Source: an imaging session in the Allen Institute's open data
# A motor cortex neuron whose strongest activity stalled the task it controlled

In this session one neuron in a mouse's motor cortex controlled the delivery of water. A burst lasting about a second could draw the spout most of the way to the mouth, and the mouse was rewarded on 90 of 105 trials. Yet two thirds of the neuron's output fell in seven long bouts that earned nothing, because the next trial had to wait for the cell to fall quiet. In those bouts it stayed active for up to a minute, together with four other cells that had already been its partners at rest.

The neuron could therefore sustain far more activity than the task asked of it, but its rewarded bursts never grew. As the session went on and the task was made harder, they came later. The cell belonged to a small ensemble that could run alone or within a broader pattern, with no sign that reward strengthened it.

## The circuit and the experiment

Excitatory neurons in layer 2/3 of primary motor cortex combine input from sensory cortex, thalamus and one another, and pass it to the deeper layers that command movement. A brain-computer interface asks whether this network can raise the activity of one member on demand. In published work with this task, the chosen cell, called the conditioned neuron, on average about doubles its activity within 40 trials while most of its neighbours change little (Daie et al., 2026, bioRxiv preprint).

Here, 22 hand-picked cells were followed at 19 frames per second, 125 µm deep, in a head-fixed six-month-old female whose excitatory neurons made the calcium indicator GCaMP6s. Activity is given as ΔF/F, the rise in fluorescence relative to baseline, so that 1 means a doubling. A cell counts as active while it shows a calcium transient well above its noise and above the background glow that all the cells share. The cells were recorded for 3.5 minutes at rest and then for 27 minutes in the task.

After a sound cue, the water port stepped toward the mouse whenever the conditioned neuron's fluorescence exceeded a threshold, and stepped faster the brighter the cell became. Nine steps within 10 seconds brought it into reach. Port movement followed this cell within about a tenth of a second, and far more closely than it followed any other (correlation 0.80, against at most 0.42). The next trial could not start until the neuron had been quiet for half a second.

Two things set this session apart from the standard protocol. First, the rule changed twice: near trial 25 the gain from fluorescence to port speed was cut by 44%, and near trial 40 the threshold was lowered. Second, every trial was followed by blue light, logged as photostimulation, during which imaging was blind. Each exposure lasted one fifth of the unlit time in the previous trial and its pause, typically 2.3 seconds but up to 15. The mouse had received brain injections, but the records do not say of what. The light may thus have been an optogenetic manipulation or a control, and there were no trials without it.

## 1. Five cells entered long bouts that stalled the task

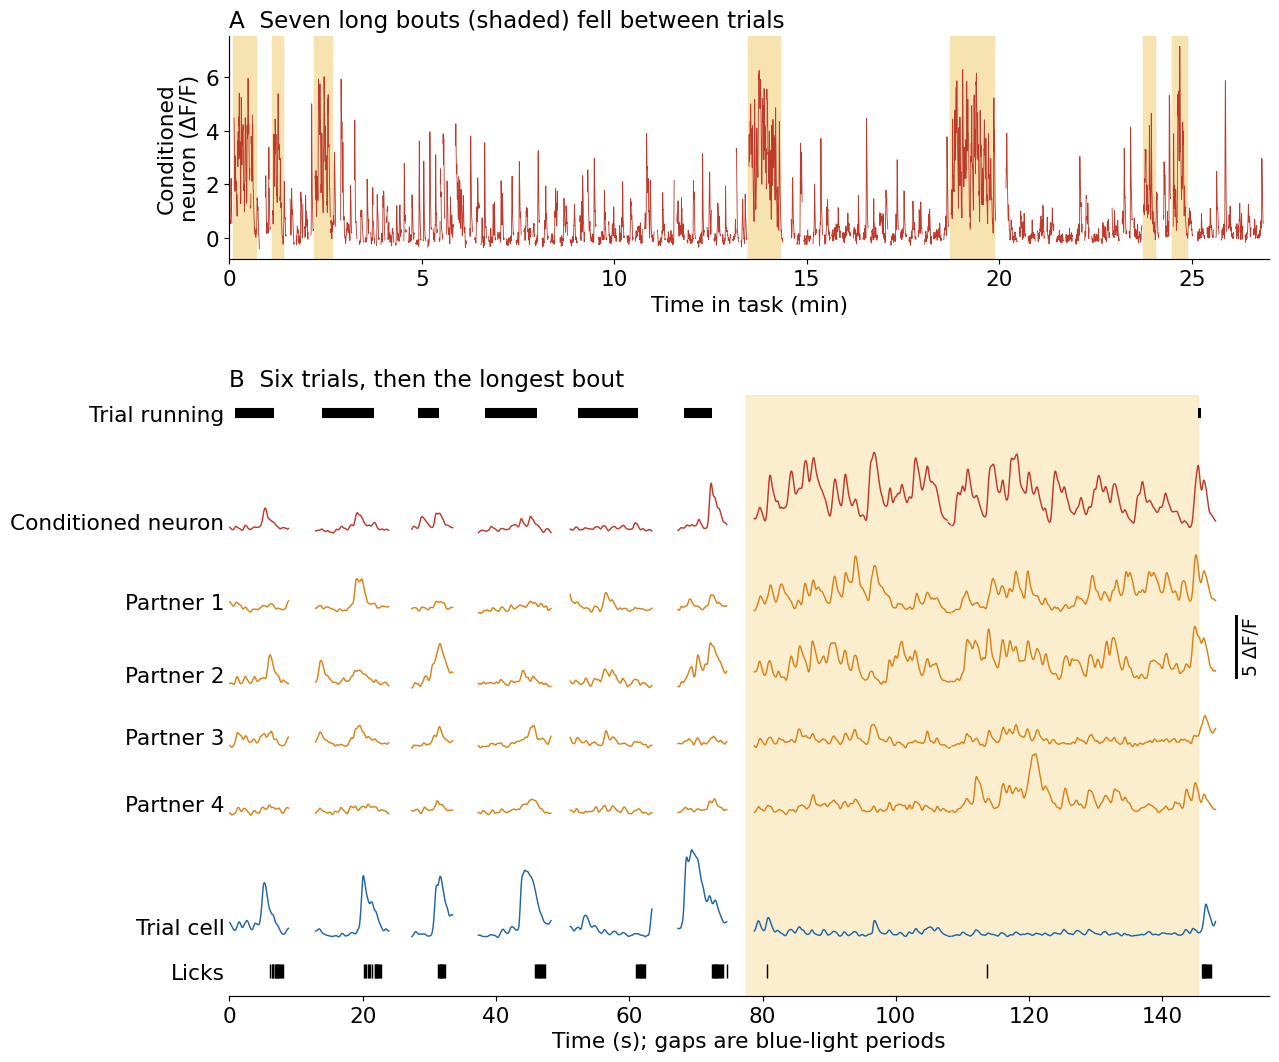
The pause between the light and the next cue usually lasted 2.3 seconds. On seven occasions it lasted 18 to 68 seconds, because the conditioned neuron would not fall quiet. These bouts came at the start, middle and end of the session and cost four minutes in all.

Within them the neuron rose and fell repeatedly but stayed above threshold 95% of the time. It averaged 2.7 ΔF/F, against 1.3 in the last second before the port arrived and 0.39 during trials. The bouts took up 19% of the usable recording and held 66% of the neuron's above-threshold signal. Trials took up 51% and held 17%. The rules favour this imbalance, since such activity would end a trial in about a second but prolongs a pause for as long as it lasts.

Four of the other 21 cells joined in, rising by 0.45 to 1.2 ΔF/F above their level in the rest of the task. Each of these partners was raised in at least five of the seven bouts. The remaining cells barely rose or became quieter, and so the bouts were not a general excitation of the tissue.

Nor were they drinking or an imaging artefact. The port registered 0.24 contacts per second during bouts, against 8.6 during drinking. The brain did shift, sitting at one particular depth, about 3 µm from its usual one, for 44% of bout time and 8% of other time. But at matched depths the neuron still averaged 2.7 ΔF/F inside bouts and 0.8 outside. The partners had their own transients and almost independent frame-to-frame noise, so they were not copies of one signal.

The shift hints at a sustained behaviour that these five cells help to produce or to sense. Grooming is my guess. It comes in episodes, would explain occasional brushes against the port, and modulates motor cortex neurons in rats (Sjöbom et al., 2020, Science Advances). No video was available to check. The light remains a possible trigger. The exposures before bouts were of ordinary length, but in five of the seven the neuron was near baseline beforehand and rose during or just after the light.

## 2. In trials the same ensemble fired within a broader pattern

A rewarded burst recruited more of the circuit than a bout did. In the second before the port arrived, ten of the other 21 cells were more active than chance would predict, including three of the four partners. The shared background, which probably comes mostly from surrounding axons and dendrites, rose to 0.34 ΔF/F. In the bouts it stayed at 0.12.

The sharpest contrast came from the brightest cell in the sample, which I call the trial cell, although it was also active for 35% of the rest period. It was active for 43% of trial time and only 9% of bout time. At moments when the conditioned neuron was about equally bright in trials and bouts, so were three of its partners, but the trial cell averaged 1.75 ΔF/F in trials and 0.09 in bouts. At such moments the other 21 cells revealed which setting the mouse was in with 81% accuracy on held-out stretches of the session, where chance is 50%.

The trial cell did not signal success. It was active for 43% of the time on both rewarded and missed trials, whereas the conditioned neuron was active for 19% and 5%. Many misses were therefore not moments when the whole circuit lay idle.

The conditioned neuron may receive two kinds of drive. One is narrow and sustained, and reaches its four partners. The other is brief and broad, perhaps tied to a movement the mouse makes to bring the port in. Some of the broad activity may also be a response to the approaching port, which happens only in trials.

## 3. Later in the session, bursts came later and grew no larger

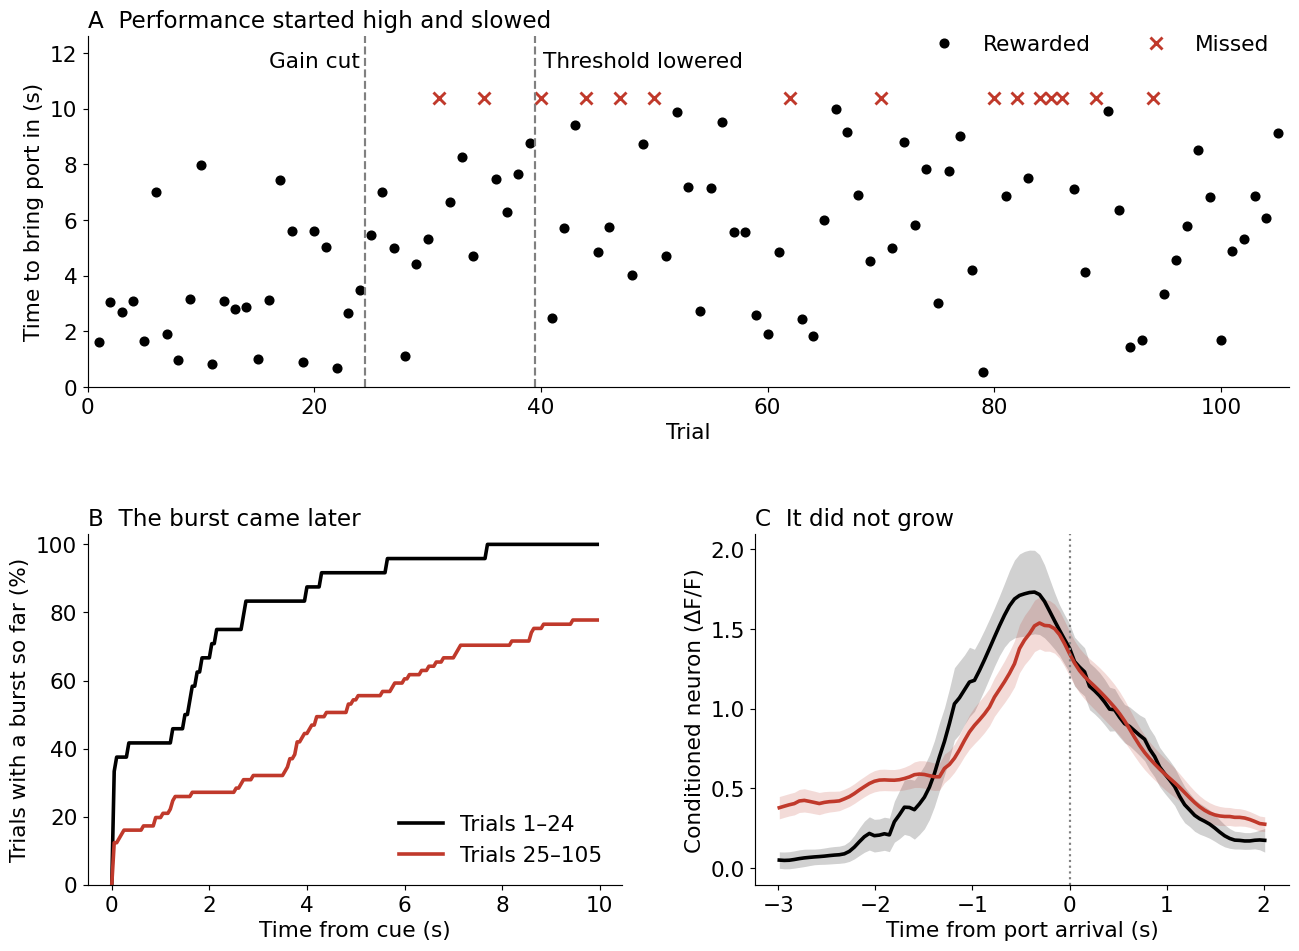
The mouse succeeded on all of the first 24 trials, with a median of 3.0 seconds to bring the port in. After the gain was cut it succeeded on 66 of 81, and the median, counting misses as slowest, rose to 6.8 seconds. The rule explains only part of this slowing. Played through the original rule, the later activity would still have needed about 5.4 seconds, although that remaining gap is statistically marginal (p = 0.06).

The neuron's timing clearly changed, though the new rule cannot be separated from time, satiety or accumulated light. It was active within three seconds of the cue on 83% of early trials and 32% of later ones (p < 0.001). On nine early and twelve later trials it was already active at the cue, and without these the figures were 73% and 22%. Its median peak on rewarded trials stayed the same, at 2.0 and 2.1 ΔF/F, and sagged to 1.5 over the last third of the session. Nor had performance improved before the gain was cut: the first and second dozen trials took 2.9 and 3.0 seconds.

The surrounding circuit also became less responsive at the start of a trial. In the two seconds after the cue, the other cells' average signal, background included, halved from 0.56 to 0.29 ΔF/F. This decline was under way within the first 24 trials (rank correlation with trial number −0.59), so the harder rule did not start it. Fading of the indicator is an unlikely cause, since the conditioned neuron's baseline did not dim and its late bouts peaked as high as its early ones. The mouse also still wanted the water, licking within about a tenth of a second of the port's arrival throughout.

The neuron produced 8.2 bursts per minute during trials against 3.5 at rest, although its mean signal was hardly higher (0.39 against 0.34 ΔF/F). Bursts began about as often just before the cue, so arousal could explain the increase. Played through the final rule, its trial activity would have won 71% of trials, and ten-second stretches of its resting activity 44%. About half of that advantage came from the shared background rather than from the cell itself.

A plausible reading is that the cue first released a broad, eager response that carried the conditioned neuron along, and that this response waned with habituation or falling thirst. Early success left little to learn, and no selective strengthening made up for the later loss. The blue light might have interfered with plasticity, but one session without a comparison cannot show that.

## 4. One cell fired just after drinking stopped

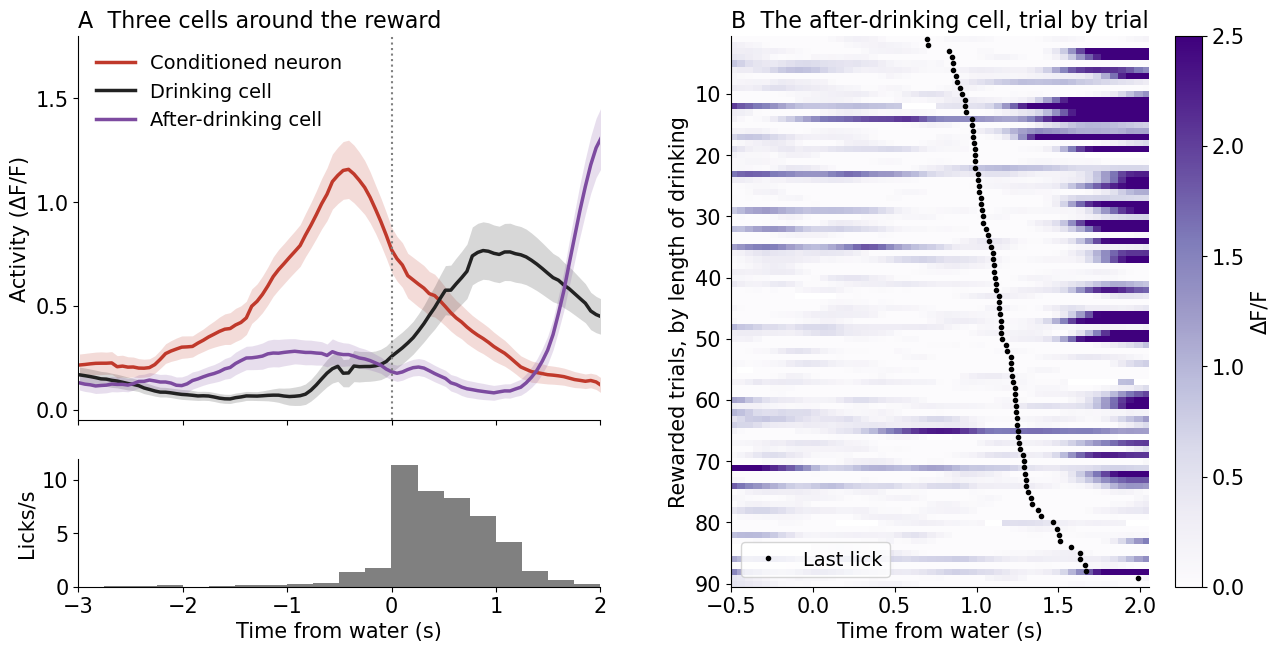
With the background removed, the conditioned neuron peaked 0.4 seconds before the water arrived and then declined. The mouse drank in a stereotyped run of about ten licks lasting 1.1 seconds. One cell favoured this period, peaking 0.9 seconds after the water. It was active for 29% of the two seconds after the port arrived and 9% of trial time.

A more surprising cell stayed low while the mouse drank and then switched on abruptly. It did so after 43 of the 90 rewards, compared with 8% of equally long windows during trials. Its rise came a median of 0.55 seconds after the last lick, and half of its onsets fell between 0.38 and 0.65 seconds. The response first appeared on trial 12 and recurred throughout the session.

The light did not evoke this response, which began about half a second before the light came on. At the same point on missed trials, the cell responded only once or twice in 15. Longer drinking delayed it (rank correlation 0.44, p = 0.003), which suggests a link to the end of licking. Against that, its timing was equally precise when measured from the water or from the last lick, with a scatter of 0.21 seconds either way. The light always followed the water by 2.2 seconds, so the mouse could also have been anticipating it.

The ends of licking bouts are marked elsewhere in the motor system, for example by cerebellar Purkinje cells whose firing ramps before licking stops (Gaffield et al., 2022, eLife). This cortical cell came too late to be the stop command. It more probably accompanies whatever follows, such as swallowing, closing the jaw or shifting posture.

## 5. The partnerships were already present at rest

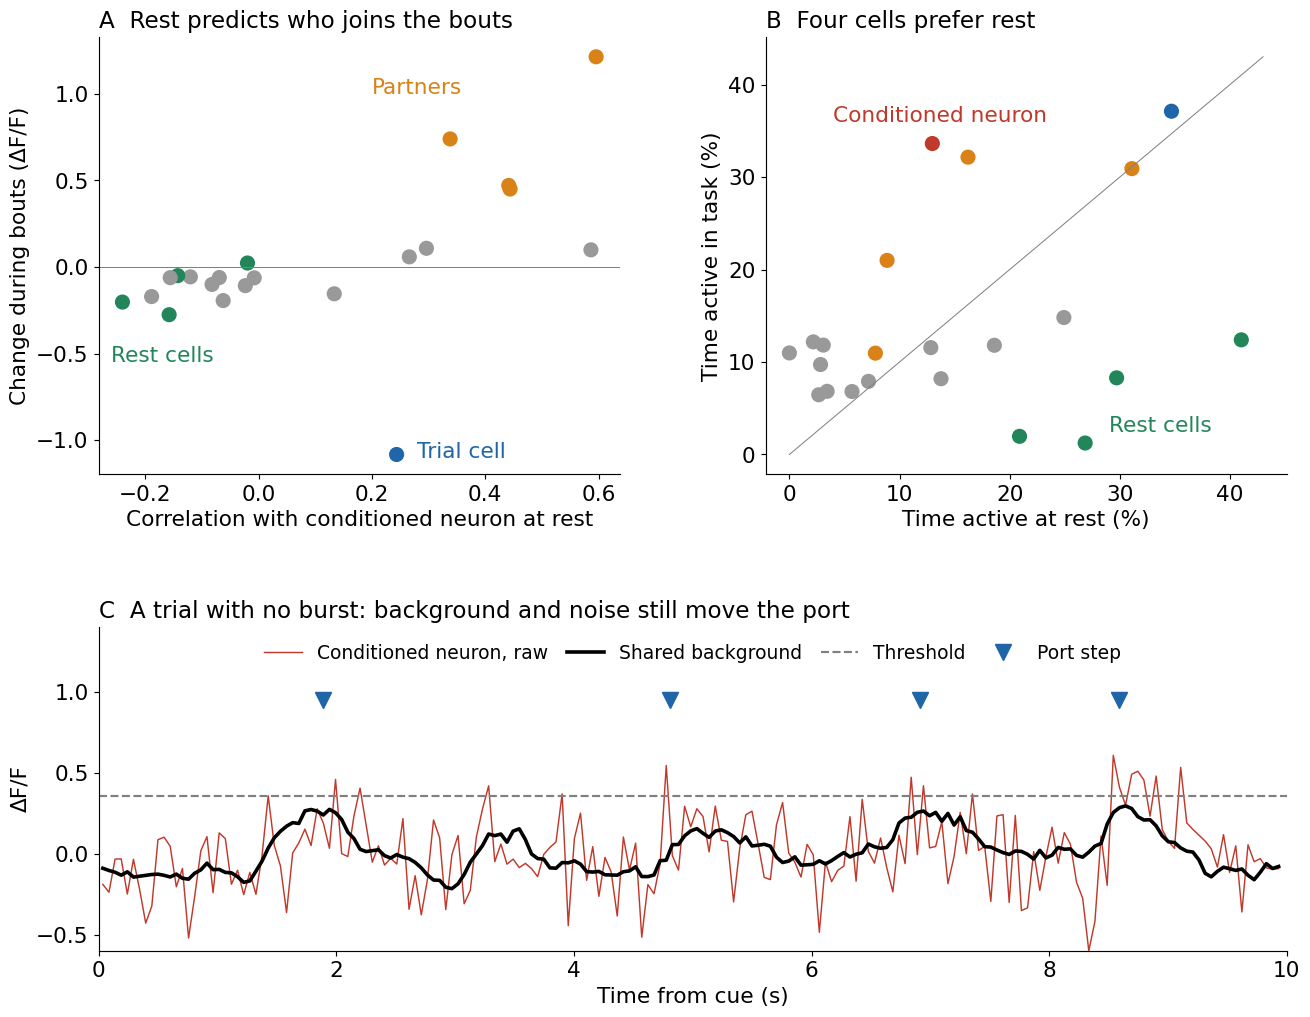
Before the task began, the conditioned neuron already fluctuated together with its future partners, chiefly in three spells of activity. They were four of the five cells best correlated with it at rest, with correlations of 0.34 to 0.60, whereas the typical pair of cells was uncorrelated once the shared background was removed. Across all 21 neighbours, resting correlation with the conditioned neuron predicted the change in activity during bouts (rank correlation 0.70).

The same continuity held for the whole sample. Across 231 pairs, the pattern of correlations at rest matched that in the task (correlation 0.56, where 5,000 shuffles of cell identity never exceeded 0.34). It matched just as well with the bouts left out (0.54).

The prediction had two notable failures. One strongly correlated cell hardly joined the bouts, and the trial cell, mildly correlated at rest, was nearly silent in them. The conditioned neuron's resting transients were also short, with none lasting more than about five seconds.

Shared inputs or recurrent connections that predate the session probably define this group, and correlations cannot separate the two. Either way, the interface was attached to a member of an existing ensemble, and it inherited whatever else that ensemble does.

## 6. Rest and task differed in which cells were active, not how many

The median cell was active for 13% of the time at rest and 11% in the task. In the task it produced 3.7 transients per minute. A typical transient peaked at 1.7 ΔF/F and lasted 1.5 seconds, and the largest tenth exceeded 4 ΔF/F. Such events probably reflect bursts of spikes, and these hand-picked cells are probably busier than their average neighbour.

The steady average concealed an exchange. Four cells that were active for 21 to 41% of the rest period fell to between 1 and 12% in the task. The most extreme went from 27% to 1%. For each of them, no equally long stretch of the task matched its resting activity. Five other cells did the reverse, including one that had no transients at rest and was active for 11% of the task.

The four rest cells dimmed by 13 to 25% at baseline, against 11% for a typical cell, but they stayed in view, still producing occasional transients of about 4 to 7 ΔF/F. Three of them also kept their resting level of activity in half a minute of recording just before the task, when the light was apparently already being delivered. Their suppression thus seems to have begun with the task itself. Inhibition recruited by engagement, or the loss of an input tied to quiet posture, could explain it. Part of the drop may reflect selection, if cells were picked because they happened to be active at rest.

## 7. Background and noise earned part of the reward

The interface read raw fluorescence. Once the threshold had been lowered, from 0.52 to 0.36 ΔF/F, background and measurement noise together crossed it in roughly a fifth of the frames in which the neuron was quiet. Steps taken outside any detectable burst rose from 12–24% of all steps to 35–50%, the ranges reflecting how strictly a burst is defined. Longer waits for a burst explain much of that rise, because such steps came at least as fast in the first 24 trials.

Played through the rule, the trials with the lowered threshold were won about 70% of the time. This fell to about 45% without the shared background, which climbed during trials, and to about a third without the frame-to-frame noise. Between two and eleven rewards, mostly late in the session, were won with no clear burst, again depending on the definition. Late success rates therefore overstate the mouse's control of this cell. When the port creeps forward on its own, waiting is partly rewarded, which may be a further reason why the bursts did not grow.

The background also carried a small, loosely rhythmic wave with a period of about 1.6 seconds, visible in the last panel above and present at rest, in trials and in the bouts. Of the steps outside bursts, 64% fell on its upper half, against 49% expected by chance. But the wave only set their timing, and removing it left the success rate unchanged. It vanished when the detector was blanked and was unrelated to the coarse record of brain motion. Slow, synchronous input to the surrounding axons and dendrites is one possible source, but a vascular or optical cause remains open.

## What the session adds

These observations come from 22 chosen cells in one mouse, with no record of limb movement or pupil size and with a light stimulus of unknown effect. Within those limits, they suggest that the conditioned neuron's capacity to fire was not what held performance back. The circuit could keep that cell strongly active for a minute, and the longest bout flared again at the next cue and won the session's fastest trial, in half a second. But the bouts were rare, and mostly they postponed reward. My guess is that how readily a neuron can be conditioned depends on whether the behaviour that best drives it is one the animal will perform on cue.

